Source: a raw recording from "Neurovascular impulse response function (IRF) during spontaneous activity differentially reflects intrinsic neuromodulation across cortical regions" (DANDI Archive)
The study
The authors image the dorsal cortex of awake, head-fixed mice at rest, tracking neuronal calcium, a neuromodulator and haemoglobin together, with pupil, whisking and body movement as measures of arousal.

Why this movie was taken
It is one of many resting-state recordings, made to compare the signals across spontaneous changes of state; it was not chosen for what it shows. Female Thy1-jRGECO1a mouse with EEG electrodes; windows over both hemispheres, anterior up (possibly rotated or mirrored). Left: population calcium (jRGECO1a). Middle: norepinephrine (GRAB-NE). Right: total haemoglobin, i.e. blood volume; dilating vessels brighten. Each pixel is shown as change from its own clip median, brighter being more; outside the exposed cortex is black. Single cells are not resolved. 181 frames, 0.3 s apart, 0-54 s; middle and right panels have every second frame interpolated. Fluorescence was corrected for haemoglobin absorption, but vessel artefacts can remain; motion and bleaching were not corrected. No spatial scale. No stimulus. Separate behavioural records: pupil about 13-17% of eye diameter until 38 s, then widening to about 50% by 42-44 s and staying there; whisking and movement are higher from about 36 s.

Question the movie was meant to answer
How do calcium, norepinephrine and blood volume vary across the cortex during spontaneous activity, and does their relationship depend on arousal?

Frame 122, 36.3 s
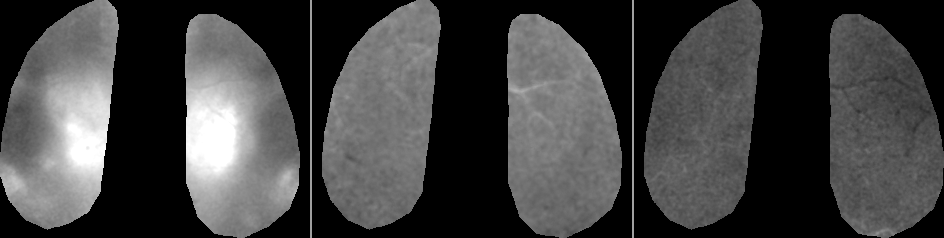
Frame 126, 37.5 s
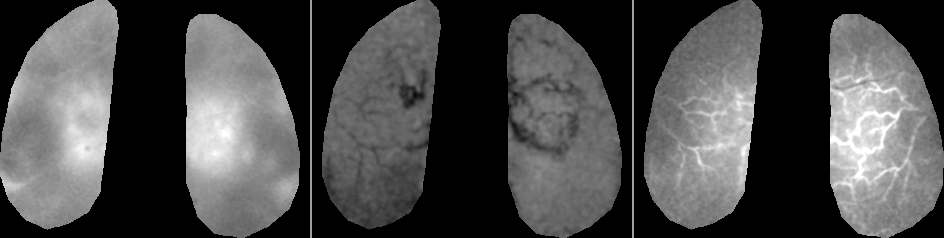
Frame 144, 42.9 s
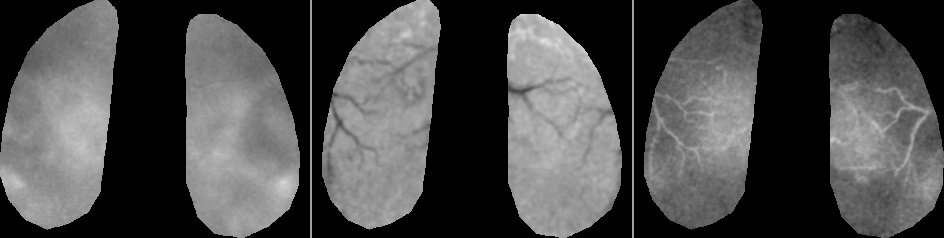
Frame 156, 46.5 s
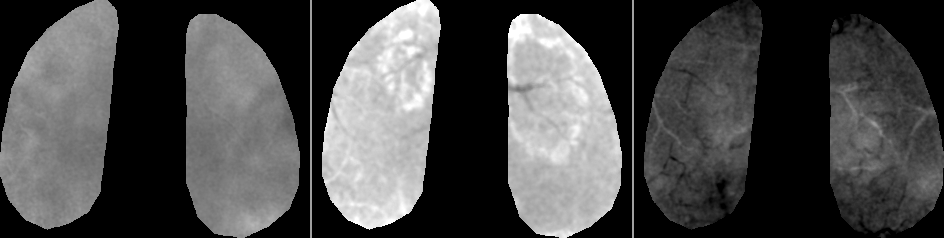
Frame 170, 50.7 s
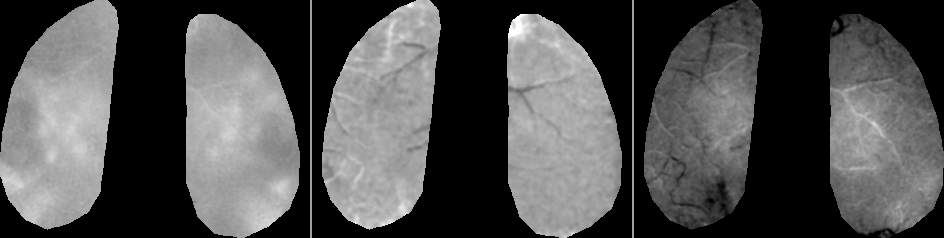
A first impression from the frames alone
A stronger burst during arousal yields less blood than the burst that opened the arousal. Seen: the 51.9-52.2 s burst is broader and, by the earlier notes, about twice the cortex-wide calcium of the 36.3 s burst. Its filling is visibly weaker and narrower than at 37.5-38.4 s, and is receding by 54.0 s. Inference: the gain from firing to blood volume is lower once pupil and norepinephrine are high, as norepinephrine-driven constriction would predict. The later burst was briefer, the starting vessel state differed, and movement may inflate calcium, so gain is confounded.

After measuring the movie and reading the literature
First arousal burst fills vessels more
In one resting mouse, the burst of cortical activity that opened an arousal was followed by three to five times more blood filling than a burst of similar size 15 seconds later, but this is one pair of bursts and the clip does not show that norepinephrine weakened the second.

First, what could not be tested or failed. Norepinephrine as the cause needs blockade or many matched bursts; neither was available. A general excess at arousal onset needs several onsets: only two were available, and it held in 1 of 2.

What is seen is one pair of bursts in one mouse. The burst that opened the arousal was followed by a medial blood-volume rise of 4.7-4.9 uM; the one 15 s later, with pupil and norepinephrine signal high, by 0.9-1.5 uM. Filling spread over 95% and 33% of cortex. The first reader's calcium comparison needs correction: above their own baselines the bursts are similar, and the later one is higher because it rides on a plateau. Blood rise per calcium is lower for the late burst in 33 of 36 medial definitions, typically by 2.7 times, but the order can reverse if the late burst is timed from 51.6 s.

Is the late response suppressed? The quiet period of the same clip does not show it. Regression puts quiet gain near late gain and opening gain well above both, and the late value lies within what unrelated blood drift gives. A different amplitude measure places quiet gain above late gain, so suppression remains possible. A burst at 40-42 s already had low gain, when the norepinephrine signal was contaminated by blood. Models with a pupil-dependent gain fit the medial late burst better but fail cortex-wide. In the other calcium movies gain falls with pupil in 3 of 4 and rises in 1.

Could processing have produced it? Display clipping would hide the contrast. Subtracting each pixel's median removes absolute blood volume, so true pre-filling is unknown. Blood was sampled every 0.6 s with interpolation, which blurs peaks of both bursts alike. Averaging over blocks mixes dependent pixels. The 54 s cut leaves a later blood peak possible, and movement was not corrected. None of these readily creates a three- to five-fold difference in blood rise; they do limit the gain estimate.

The dataset's abstract already reports that calcium-based prediction of haemodynamics fails at high arousal and invokes norepinephrine constriction. Literature opened agrees that coupling depends on arousal and is mixed on noradrenergic sign. What is left is an example, and a weak lead on arousal onsets that the full recordings could settle.

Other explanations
1. Norepinephrine constriction alone: fits the dataset's abstract and the GRAB/pupil timing; low gain at 40-42 s and the quiet control do not favour it. GRAB mirrors HbT at zero lag before 36 s (r -0.60), so its 38-40 s dip may be absorption residue and norepinephrine then is unknown. 25%.
2. Vascular history or pre-filling: onset HbT correlates negatively with gain in 5 of 5 calcium movies (r -0.43 to -0.73), partly by arithmetic. Against a pure ceiling: the late burst starts at 0.9-1.5 uM, below the 3.8 reached earlier. 15%.
3. Artefact or slow vasomotion unrelated to calcium: clipping works the other way. Spontaneous HbT drift can produce the late gain by itself but not the opening gain (main movie). Movement is present around both bursts and was not corrected; I could not estimate it from median-subtracted maps. A second blood peak after 54 s cannot be excluded. 10%.

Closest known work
Nearest: the source abstract, dandiset 001543 (opened): same dataset and signals, same general claim. Left over: only one burst-pair example.
PMC11209646 (opened, passages): arousal relates differently to cortical voltage and haemodynamics in awake mice; discusses NE constriction as a possible cause. No burst-pair gain in the passages read.
PMC10923894 (opened, passages): noradrenergic ablation both attenuated and augmented sensory hyperaemia, so the sign of the NE effect is mixed. Single arterioles, sensory stimuli.
PMC10592480 (opened, passages): spontaneous calcium and HbT in awake mice, broadly consistent with a linear gamma kernel; no gain at arousal onset in the passages read.
PMC9010417 (opened, passages): locomotion timing changes sensory-evoked haemodynamics; stimulus-evoked.
PMC7758068 (opened, one passage returned; abstract): HbT and coupling differ between sleep and wake.
PMC3519408 and PMC4131012 could not be opened.

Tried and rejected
Clipping as cause. 'Twice the calcium' as a rise. One linear or biphasic calcium kernel (over-predicts the late level). Additive GRAB or pupil terms: GRAB improves the medial held-out R2 from -2.78 to -1.46 but still fits badly.
Went against my earlier reading: a general opening excess failed in the second onset; medially the excess over rest is two-fold, not three-fold; the late gain is inside a drift null, so 'equal to rest' means 'not measurable as different'; the gain ratio can fall below 1 with a 51.6 s onset; the SD ratio ranks medial rest (0.67) above opening (0.59). The max-minus-onset metric has a null bias of 0.53 uM, comparable to resting event rises of 0.67-0.92.

